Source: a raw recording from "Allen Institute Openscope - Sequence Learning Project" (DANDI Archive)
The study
Head-fixed mice on a running wheel passively watch three 2 s greyscale natural movie clips (A, B, C) while two-photon microscopy images four visual cortical areas at two depths each. Random-order sessions come before and after training on the fixed sequence A-B-C. The study asks whether cortical neurons come to predict a learned sequence, and whether this is common to several areas.

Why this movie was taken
One recording of many, not chosen for its content; random-order session, 3 earlier training sessions on record, 55 min in. Awake female mouse 687158 (132 days, Cux2-CreERT2;Camk2a-tTA;Ai93), lateromedial visual cortex (LM), 159 um deep. GCaMP6f in upper-layer excitatory neurons brightens when a cell fires. Left: fluorescence, fixed contrast. Right: dF/F against each pixel's median in this clip, 0% black to +66% white; flickering speckle is noise. Single plane, motion-corrected, smoothed, 4 raw frames averaged; 142 frames, about 0.42 s apart, 0-59.32 s; 1.2 um pixels. Running speed 0 throughout. Onsets (s): A -1.2, 8.8, 34.9, 36.9, 50.9, 52.9; B 2.8, 6.8, 10.8, 16.9, 18.9, 20.9, 26.9, 28.9, 30.9, 40.9, 46.9; C 0.8, 12.8, 42.9, 54.9; grey 4.8, 14.9, 22.9, 24.9, 32.9, 38.9, 44.9, 48.9, 56.9, 58.9.

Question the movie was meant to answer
Which cells, if any, change fluorescence, when, and is there any relation to particular clips or grey screen?

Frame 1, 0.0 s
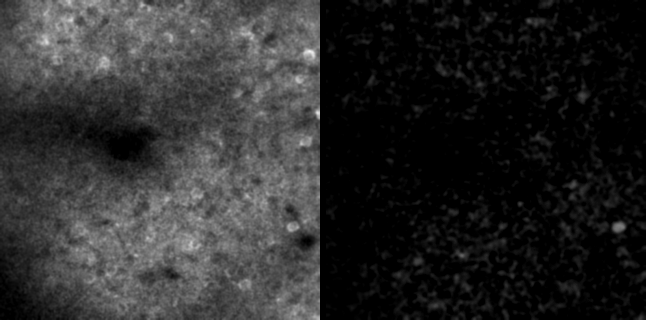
The system is a patch of layer 2/3 in the lateromedial visual area of an awake, stationary mouse. Its Cux2-lineage excitatory neurons carry GCaMP6f: spikes open voltage-gated calcium channels, calcium binds the sensor, and fluorescence climbs quickly, then decays over several hundred milliseconds, so single spikes may be lost and bursts show best. The somata appear as pale rings because the sensor is largely kept out of the nucleus, set in a haze of labelled dendrites and axons. The broad dark band is probably the shadow of a surface vessel absorbing light, and the smaller dark spots are probably vessels in cross-section or unlabelled cells, so silence there says little.

LM neurons normally receive input from V1, thalamus and higher areas, and upper-layer firing is usually sparse and selective. The experiment asks whether their activity follows particular clips or grey, with the order here random after three earlier training sessions.

Clip A has been on for 1.2 s. One neuron, a ring-shaped soma beside two dark spots in the well-lit tissue, stands clearly above its own median, so it has probably fired recently. The other somata stay near baseline, including several with bright resting fluorescence, which reflects sensor level or resting calcium rather than current firing. One frame cannot tell a response to A from spontaneous activity.

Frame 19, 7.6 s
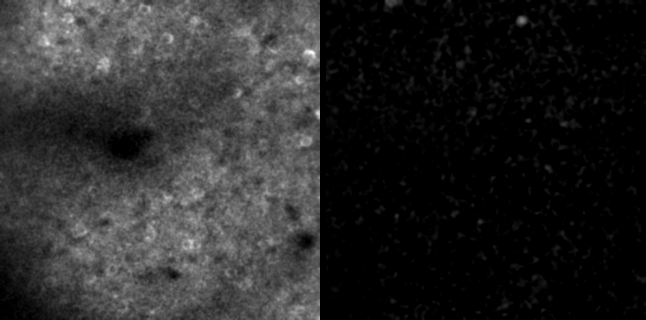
Activity passes briefly from one scattered neuron to another, with no cell staying active throughout, as expected of sparse layer 2/3 firing. The neuron lit during clip A is back near baseline 0.5 s into C, consistent with a short burst. By then a different soma is raised, and late in C several other cells show weaker signals. The strongest burst of this stretch follows: a soma near the border beyond the vessel shadow goes from baseline to about +80% at 2.9 s, just as C gives way to B, and is gone within a second. The end of C most likely drove it, since B had run for only 0.1 s. One second into B, a neighbour of the first neuron, nestled against the dark spots, is the clearest of a few active cells.

The surrounding neuropil also rises broadly, most in late C, then falls through B and is lowest in grey. This may be shared input to dendrites and axons, or a change in arousal, but slight axial movement could do the same.

Just after grey begins, a small compact soma or process flares; it could be an offset response, a late response to B, or spontaneous. It is quiet by 6.3 s. When B returns, a neuron at the far side of the vessel shadow is raised, while the cells active in the earlier B sample are not, so neither yet shows clip preference.

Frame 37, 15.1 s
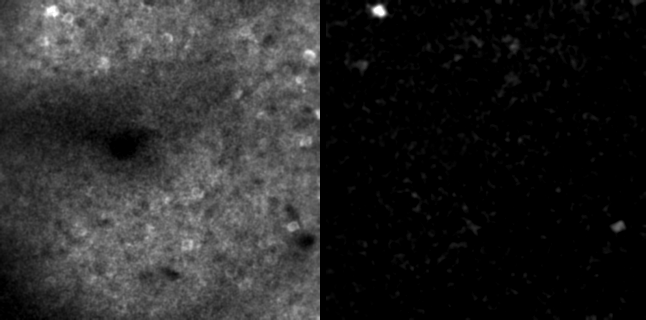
Three neurons fire together late in clip B on two presentations, the first repeatable stimulus relation so far. One soma below the vessel shadow, one near the paired dark spots and one beside the lower dark patch are raised at 8.8 s and again at 12.6 s, roughly 2.0 and 1.8 s after B onset. Their relative strengths differ, as expected from trial variability or slightly different sampling times. They are quiet about 0.7 s into each B, and almost at baseline again at 10.1 and 13.9 s, so they probably respond to particular late image content. Since A follows one B and C the other, these bursts do not announce a specific next clip. Neuropil rises modestly through both of these B clips, probably reflecting shared input.

A second relation appears at the end of C. The soma near the border beyond the shadow, which burst as the first C ended, is raised again from 14.7 s, 1.9 s into this C, and peaks at 15.1 s as grey begins, so late C drives it more plausibly than grey. A cell cut by the field's dimmer edge bursts 1.5 s into C.

In mid-A a neighbouring pair in the lower tissue fires in order, one soma at 9.7 s and the other at 10.1 s. A weaker soma between the dark spots is raised as grey starts, which could be offset or spontaneous firing.

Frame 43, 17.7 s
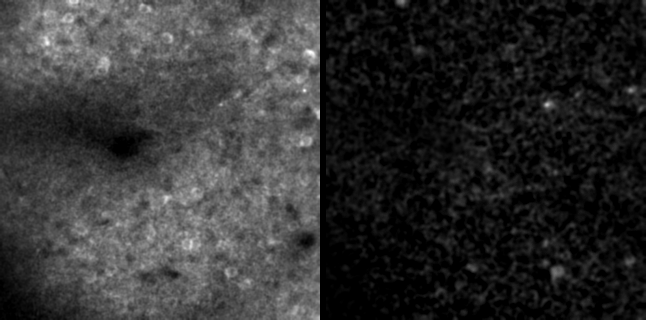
The network falls nearly quiet in grey, then re-engages when B returns. The soma that was strongly active at the start of grey is almost at baseline by 15.6 s, as expected after a short burst with GCaMP6f's fast decay.

At 15.6 s, 0.7 s into grey, two elongated structures below the vessel shadow, probably dendrites or obliquely cut somata, flare amid a local neuropil rise. One fades over about 0.8 s, which favours real calcium entry. However, dark landmarks also change and only the lower tissue is affected, so brief axial movement could contribute. By 16.8 s almost nothing is active.

At 17.2 s, 0.3 s into B, a soma near the far edge and the surrounding neuropil rise, probably from renewed visual drive. By 17.7 s the neuropil signal has climbed further across the field, to about 7% above its level at the end of grey, while that soma has dimmed; a ring-shaped neuron in the lower tissue and a few small spots are weakly raised. Fine processes appear near the shadow, but the tissue's resting pattern otherwise looks unchanged, so they are more likely active dendrites or axons than a shift of plane. The strong three-cell late-B pattern has not recurred, consistent with its late timing.

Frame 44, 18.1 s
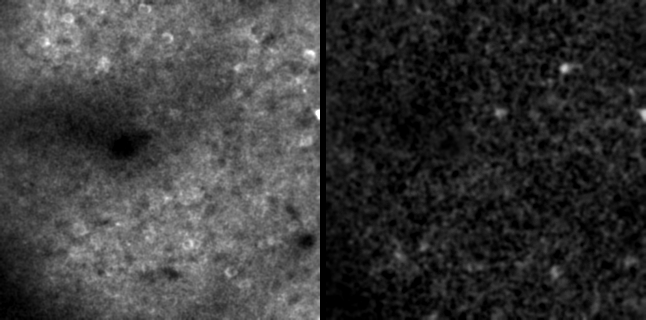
Shared input builds and firing passes to a new set of neurons 1.2 s into B. The neuropil brightens across the whole field, now about 10% above its level at the end of grey, as expected when many dendrites and axons are driven together by a clip that follows a blank screen; an arousal change could add to it. A compact soma above the vessel shadow's tapering end, a weaker one at the shadow's margin and a cell cut by the field edge all rise from near baseline within one 0.4 s sample, quick enough for calcium entry during short bursts. The ring-shaped neuron in the lower tissue remains weakly raised.

The small spot that was brightest at 17.7 s has vanished along with the fine process it sat on. It may have been a dendrite or axon with a very brief calcium signal, since the resting tissue gives no clear sign of a shift, but one appearance cannot settle it. The new somata stand above their own medians and above the general rise, so firing is the likely explanation, though one mid-B sample cannot establish preference.

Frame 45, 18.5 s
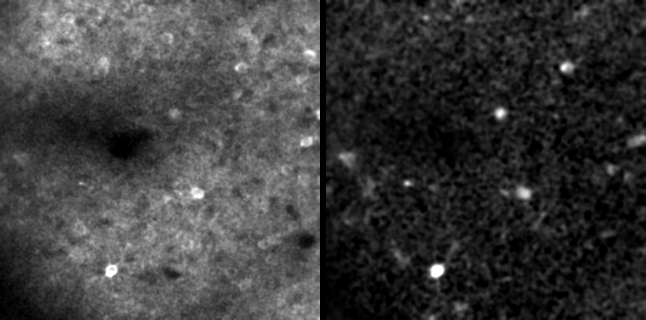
Late in clip B, 1.6 s after onset, a new burst recruits several neurons at once. A soma left of the lower dark patch jumps from near baseline past the display maximum within 0.4 s, and a second, below the vessel shadow, also rises strongly. These are two members of the late-B trio, caught slightly earlier in the clip than before; the cell by the paired dark spots is not clearly raised. A thin process leading from the brightest soma is faintly lit, probably a dendrite carrying calcium from back-propagating spikes or synaptic input.

The soma at the shadow's margin brightens further and the one above its tapering end stays raised, so both probably continue firing through B. The diffuse neuropil signal is at its highest so far, so these bursts ride on strong shared input.

The field-edge cell falls back within 0.4 s and a weakly raised ring in the lower tissue fades. GCaMP6f loses most of its signal in that time once firing stops, so ended bursts explain both without a plane shift.

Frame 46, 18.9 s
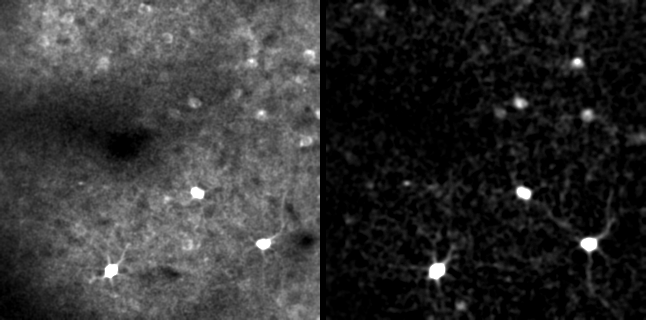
The late-B ensemble is now complete. The neuron near the paired dark spots, almost at baseline 0.4 s earlier, jumps past the display maximum, and its two partners are now saturated too. The soma beside the lower dark patch led, the one below the shadow followed and this one joined last, perhaps because each prefers slightly different late images. This is the ensemble's third appearance, about 2 s after B onset. Here B followed grey and leads into another B, so the burst again tracks B's late content rather than a particular next clip.

Dendrites light up around two of the somata, probably from back-propagating spikes opening calcium channels, which favours intense firing over plane shift. A fainter fourth soma below the patch is raised with them.

Above the shadow, the two somata active at 18.5 s fade while neighbours of each rise, with another cell to one side, suggesting that firing passes between nearby neurons. The diffuse neuropil signal has dropped from its peak 0.4 s earlier while the trio reaches its maximum, so the trio's strongest firing comes after the broad drive and is probably selectively driven.

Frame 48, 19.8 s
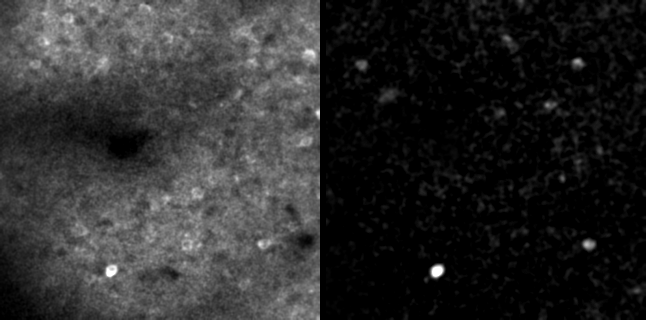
The late-B ensemble shuts down as B restarts, but its members recover at different rates. The neuron below the vessel shadow falls from saturation to about a third of its peak within 0.4 s and is near baseline by 19.8 s. The one near the paired dark spots stays saturated at 19.4 s and is only moderately raised by 19.8 s, while the soma beside the lower dark patch is still past the display maximum. This order does not mirror recruitment, so the leader probably fired more strongly or longer; saturation hides the peaks. Its signal 0.9 s into B is most likely carry-over, since the trio was quiet early in previous B clips.

The lit dendrites have largely faded by 19.4 s, ahead of the two persistent somata. Thin processes, with more membrane per volume, typically clear calcium faster.

Above the shadow, a soma on the far side flares 0.5 s into B and is fading by 19.8 s. It also burst at 13.0 s, just after another B clip ended, so it may respond to the end of B or to the change of clip. Most others active at 18.9 s have dimmed, and neuropil has returned to its usual level.

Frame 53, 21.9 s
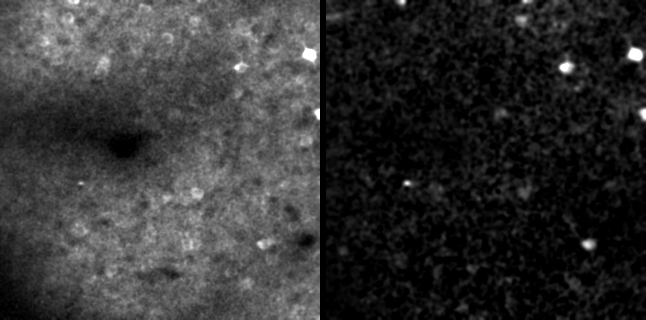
The late-B ensemble fires for a fourth time, so it follows B's content closely even when B repeats. The soma beside the lower dark patch had decayed to a weak signal by 20.2 s. All three members are then strongly raised together at 20.6 s, 1.7 s after onset, so this is a new burst rather than carry-over. As the next B starts, the cell below the vessel shadow and the one beside the lower dark patch dim first, and the one near the paired dark spots persists to 21.9 s. This reverses the earlier persistence, so burst strength probably varies between trials.

At 21.5 s, 0.6 s into the new B, a neuron by the field edge fires intensely, lighting several dendrites, probably through back-propagating spikes. By 21.9 s these have mostly faded while its soma stays saturated. A soma above the shadow's tapering end and a cell cut by the edge then flare, probably the pair seen mid-B at 18.1 s. That suggests a separate mid-B response, though the edge cell remains vulnerable to movement. A brief flare at the top border at 20.2 s is an isolated event.

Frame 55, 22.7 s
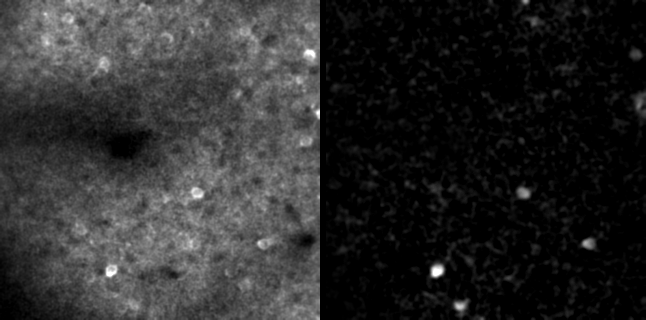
Firing hands over within clip B from the mid-clip neurons to the late-B ensemble, which is active for the fifth time, 1.8 s after onset and just before grey. The soma beside the lower dark patch jumps from baseline to saturation by 22.7 s, and the one below the shadow rises with it. The neuron near the paired dark spots had decayed by 22.3 s, then brightens again, so it has fired anew. This ensemble has now preceded A, C, B and grey, strengthening the case that B's content drives it. The lower soma that accompanied it at 18.9 and 20.6 s joins again, so it is probably a weaker fourth member.

The soma above the shadow's tapering end fades within 0.4 s and the edge cell dims a sample later, while the shadow-margin soma peaks briefly at 22.3 s. All three were active mid-B at 18.1 s, supporting a repeatable mid-B group. The intensely firing neuron by the field edge decays stepwise, consistent with calcium clearance.

A tiny spot below the shadow vanishes by 22.7 s. The same spot was lit at 18.5 s, so it is probably a process that is active in mid-to-late B rather than a trace of plane shift.

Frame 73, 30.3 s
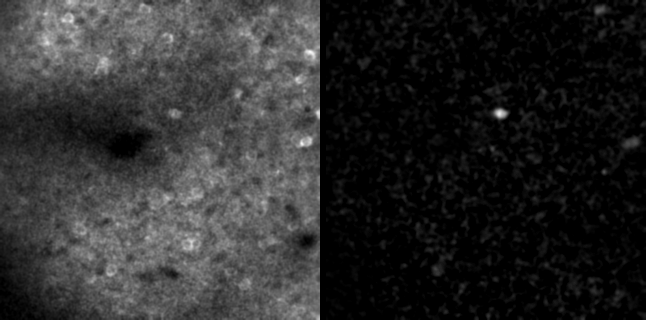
The late-B ensemble stays silent through grey and fires again when B returns, so its bursts are tied to clip content rather than a self-sustaining two-second rhythm. By 24.0 s, 1.1 s into grey, its calcium has cleared, and only a weak elongated structure in the lower tissue and a spot near the top border are raised. The three neurons are quiet at 25.2 and 26.5 s, around the times when a clip would be ending.

B's restart alone does not recruit them, as the field is almost silent 0.9 s into the clip. At 29.0 s, as one B gives way to another, all three are strongly raised for the sixth time, two past the display maximum. The neuron by the paired dark spots also lights a dendrite, favouring intense firing.

By 30.3 s, 1.4 s into the next B, only a faint signal remains beside the lower dark patch, either residual calcium or early recruitment. A compact soma at the shadow's margin is now brightest, probably one of the mid-B group, though its usual edge partner is not clearly active.

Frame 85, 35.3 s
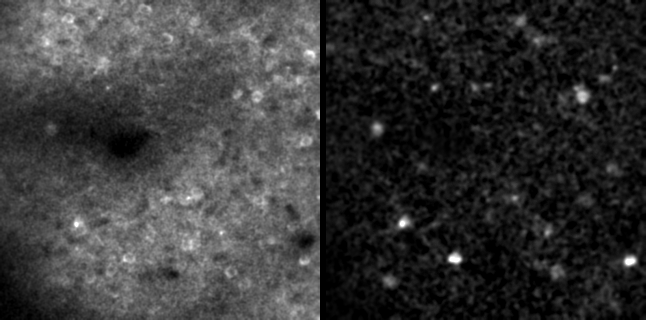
The late-B ensemble fires twice more, its seventh and eighth appearances, then goes silent in grey, so clip content still explains it best. All three neurons are raised together at 30.7 s and still at 31.1 s, 0.2 s after that B ends, the one beside the lower dark patch strongest. By 32.0 s they are near baseline. In the next B the patch cell leads again, rising by 32.4 s, and at 32.8 s, 1.9 s into the clip, all three fire. Now the other two dominate, and the cell near the paired dark spots lights a dendrite, so each member's burst strength varies between trials.

Between these bursts, a soma above the shadow's tapering end fires intensely with lit dendrites, while the shadow-margin soma is weakly raised again, supporting a mid-B group.

By 34.5 s calcium has cleared. At 35.3 s, 0.4 s into A, scattered cells and the neuropil rise together. One soma by the shadow's tapering end and, more weakly, one near the lower dark patch also rose 0.5 s into the previous full A, at 9.3 s, so an early-A response is taking shape. New rings look unfamiliar mainly because these neurons are dim at rest; a slight plane shift may add to the weaker ones.

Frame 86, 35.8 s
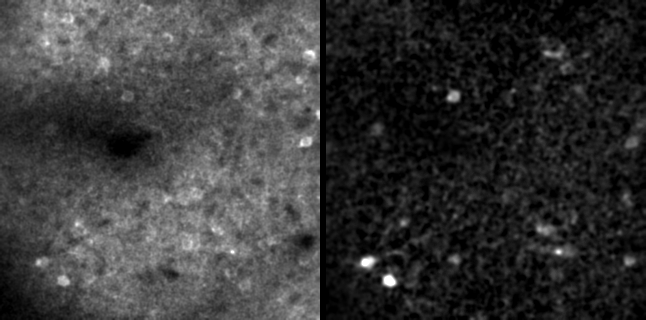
Early in clip A, strong firing passes to two neighbouring neurons in the lower tissue, at the opposite side of the field from the paired dark spots. By 35.8 s, 0.9 s after onset, both are near twice their baseline. One was already weakly raised at 35.3 s, while the other rises from near baseline. They are the neighbouring pair that fired 0.9 and 1.3 s into the earlier A, so an A response has now repeated; the next A, at 36.9 s, can test it again. A faint curved process beside them may be a dendrite carrying calcium, though its owner is unclear. A ring-shaped soma in the vessel shadow is also raised.

Meanwhile, the cells raised at 35.3 s dim together, the strongest keeping a quarter to a half of their signal after 0.4 s. Undoubted bursts, such as those of the late-B trio, fall about as fast when firing stops, so calcium clearance is enough to explain it. The diffuse neuropil signal remains as high as at 35.3 s, the broadest rise since the clip that followed grey at 16.9 s, which points to renewed shared input after the blank screen.

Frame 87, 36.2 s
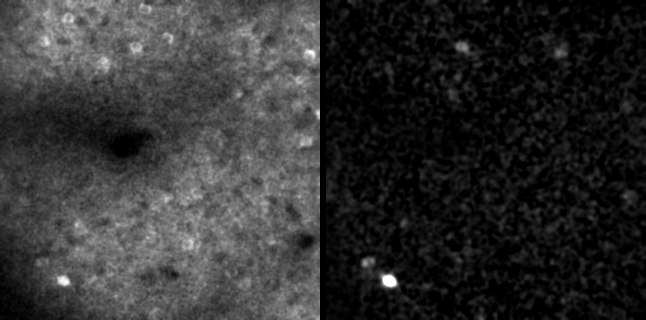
The response to clip A moves from one member of the lower-tissue pair to the other, 1.3 s after onset. The second neuron was already past the display maximum, but its soma is now brighter in the raw fluorescence, rising from about +95% to +145%, so calcium is still accumulating and it has probably kept firing. Its neighbour falls from about +100% to +40%, the pace expected once a burst stops. The same order was seen in the earlier A, where the neighbour peaked first and this neuron followed 0.4 s later. The two therefore probably prefer successive images of the clip, and the repeat makes the pair a stronger candidate for an A response than any single burst.

The weaker signals beyond them fade almost together, including the soma in the vessel shadow and a tiny bright process in the lower tissue, as the diffuse neuropil signal halves. Another ring, only weakly raised, appears farther above the shadow. This fits a brief wave of early-clip drive ending, without need of a plane shift.

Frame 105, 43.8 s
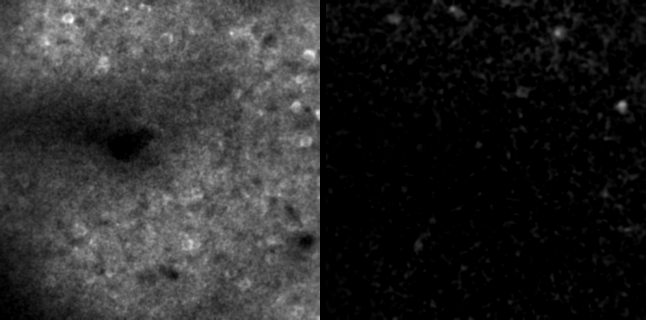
The second clip A repeats the first A's sequence, and after a quiet grey the late-B ensemble returns at the end of B. At 37.0-37.4 s a soma by the shadow's tapering end is near +90%, as it and a cell near the lower dark patch were raised 0.4 s into the first A; a neighbour of the former is also raised. At 37.9 s both lower-tissue neurons fire strongly, 1.0 s into A, having dropped beforehand, and at 38.3 s the second still leads while the first fades. This is the third A in which they fire in that order, so the A response is well supported.

Late in A, two widely separated somata fire intensely, one nestled against the paired dark spots. It is the neuron seen 1 s into earlier B clips, not the late-B member nearby, which stays silent.

By 40.0 s calcium has cleared. B's restart brings a broad neuropil rise, and a neuron between the dark spots bursts at 42.1 s. The late-B trio is still silent at 42.5 s, then all three rise together at 42.9 s, 2.0 s after onset, for the ninth time, and are back at baseline by 43.8 s. The next clip is C, whose first 0.9 s adds only a weakly raised soma near the edge.

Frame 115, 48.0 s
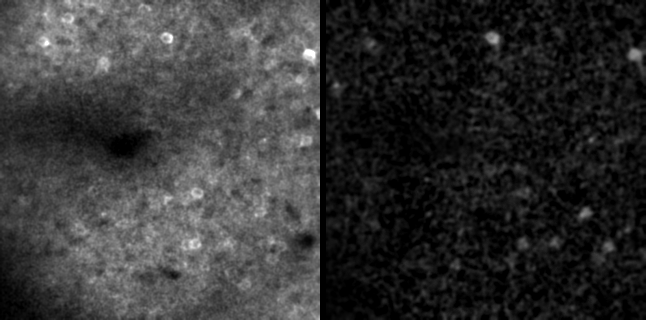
Late in clip C, firing recruits a short-lived group, then the network falls nearly silent in grey and re-engages by mid-B. A cell cut by the field edge fires intensely at 44.2 and 44.6 s, 1.3-1.7 s into C; it also burst 1.5 s into the C at 12.8 s, so it has now responded late in two C clips. At 44.6 s a soma below the vessel shadow is strongly raised, and weaker spots lie near the shadow's lower margin. By 45.0 s, 0.1 s into grey, only one soma there remains clearly active and is slightly brighter, so it probably kept firing. The others drop within 0.4 s, close to the pace of other strong bursts that end, so no plane shift is needed. The border soma that fired at the end of the two earlier C clips rises only faintly.

By 46.7 s calcium has cleared. B's restart brings little at 47.1 s, but by 48.0 s, 1.1 s in, a ring-shaped soma above the shadow, a bright one by the field edge and several weaker lower cells rise together, with a diffuse neuropil increase suggesting shared input. The bright one fired in mid-B at 21.5 s, but the shadow-margin soma is not clearly raised, so support for the mid-B group is partial.

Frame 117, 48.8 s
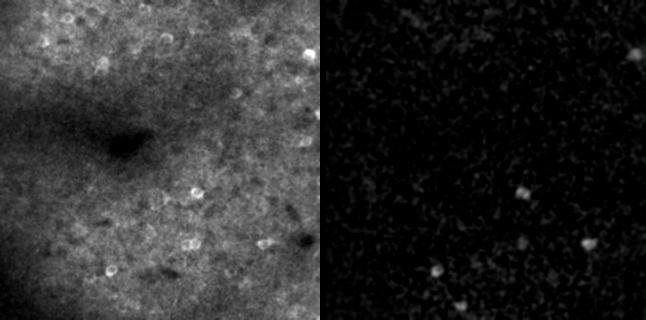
The late-B ensemble fires for the tenth time, and its members are recruited almost together. At 48.4 s, 1.5 s into the clip, none of the three is clearly raised. By 48.8 s the neurons below the vessel shadow, near the paired dark spots and beside the lower dark patch all stand well above baseline, joined by the weaker lower soma that has accompanied them in earlier B clips. None exceeds the display maximum, so this burst is probably weaker than many earlier ones, or caught while calcium is still rising. Recruitment again fell between about 1.5 and 2 s, as in the B that began at 40.9 s, so the timing within the clip is consistent.

The mid-B activity gives way first. The ring-shaped soma above the shadow is near baseline by 48.4 s, and most weaker lower cells fade with it. The field-edge neuron brightens, then dims as calcium clears. Diffuse neuropil signal falls as the trio fires, so their drive is probably selective rather than a general rise in input.

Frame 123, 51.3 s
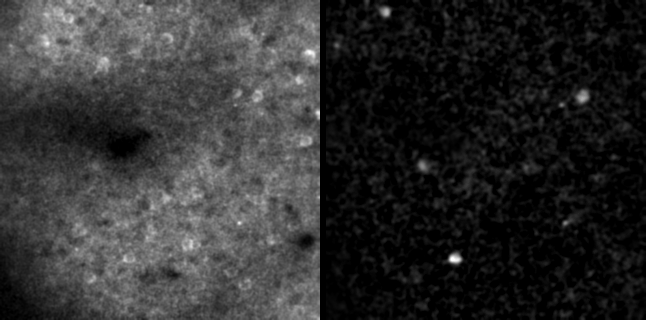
The late-B ensemble shuts down as B gives way to grey, and the network stays nearly silent until clip A begins. By 49.2 s its members are almost at baseline, with only the neuron near the paired dark spots still faintly raised. The signal was therefore not about to climb further, so this was probably a weak burst. From 49.6 to 50.5 s almost nothing is active, and grey again fails to sustain the ensemble.

Around A's onset, four scattered somata begin to rise faintly together. By 51.3 s, 0.4 s into the clip, the main ones are stronger: one in the lower tissue near the dark patch, at about +65%, one by the shadow's tapering end at about +40%, one below the shadow, and one near the top border. The first two were also raised 0.4-0.5 s into each earlier full A, so they now look like early-A responders rather than chance. Neuropil rises diffusely, consistent with renewed visual input after grey. The tissue's resting pattern is otherwise unchanged, so there is no clear evidence that movement of the plane creates these signals.

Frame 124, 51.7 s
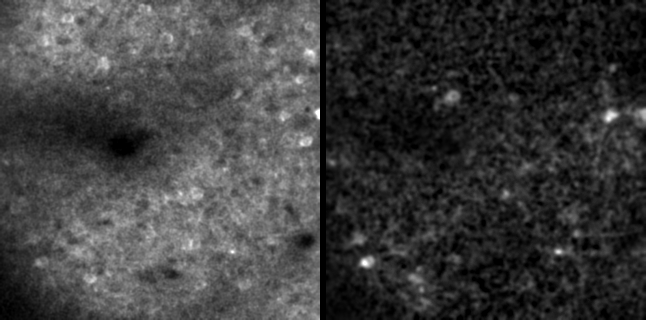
The next stage of clip A's sequence begins 0.8 s after onset. The first of the two lower-tissue neurons, on the side opposite the paired dark spots, rises from baseline to about +70%. It fired 0.9-1.0 s into each of the three earlier full A clips, so this is its fourth repeat. The ring-shaped soma in the vessel shadow and a bright spot in the lower tissue are also raised; both were lit at the same clip time at 35.8 s, so they too probably belong to the A response. Another soma near the far edge and the cell cut by that edge rise as well, but these have no such history in A.

The somata raised at 51.3 s have dropped to a third or less of their level, the usual pace once firing ends. Neuropil brightens diffusely to its highest level in the recording, about 9% above its median, so many dendrites and axons are probably driven together. New puncta and a fine straight process could be part of this activity; a small displacement cannot be ruled out, but the resting tissue shows no clear one.

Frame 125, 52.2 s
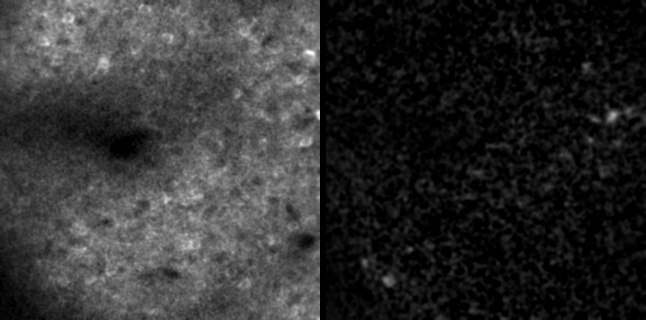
Activity collapses across most of the field by mid-clip A, 1.3 s after onset, probably because the brief early drive ends. The field-edge soma dims but stays moderately raised beside a short lit process, probably a dendrite, so it is the most persistent active neuron away from the pair. The cell cut by that edge and the ring-shaped soma in the shadow fall to near baseline within 0.4 s, while the fine straight process and bright punctum vanish. The diffuse neuropil signal drops with them, from about 9% to 3% above its median.

In the lower tissue, the first of the A pair falls from about +70% to +20% while its neighbour rises from +10% to about +30%. This is the same handover, at the same clip time, as in the earlier A clips; only its size has changed, with the second neuron much weaker than at 36.2 s. The order therefore seems set by the clip's images, while response strength varies from trial to trial.

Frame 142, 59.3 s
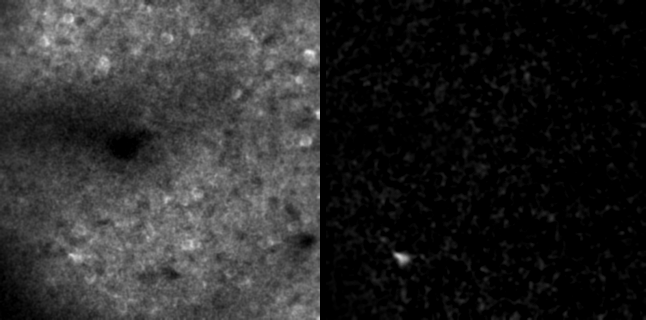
Without clip B, the late-B ensemble stays absent, while A repeats its sequence and C again recruits cells near its end. In the second A, the soma by the shadow's tapering end is raised 0.1-0.5 s after onset, the first of the lower-tissue pair, the ring in the shadow and the bright spot follow at 53.9 s, and the pair's second neuron rises at 54.3 s. The A response has therefore appeared in all five full A clips. The two somata active late in the earlier doublet do not recur at 54.7 s.

As C starts, two somata above the shadow burst at 55.1 s and fade by 55.5 s, when weaker signals appear near the paired dark spots and to one side of the lower dark patch. Neither is a late-B member; all three of those stay at baseline. By 1.9 s other cells are raised, including the border soma that fired at the end of the first two C clips and one below the shadow that fired late in the previous C. Neuropil rises as in the first late C, consistent with shared input.

By 58.1 s grey is nearly silent. An elongated structure, probably a dendrite or obliquely cut soma, flares at 59.3 s; because grey follows grey, spontaneous activity is likely. One minute cannot show learned prediction.

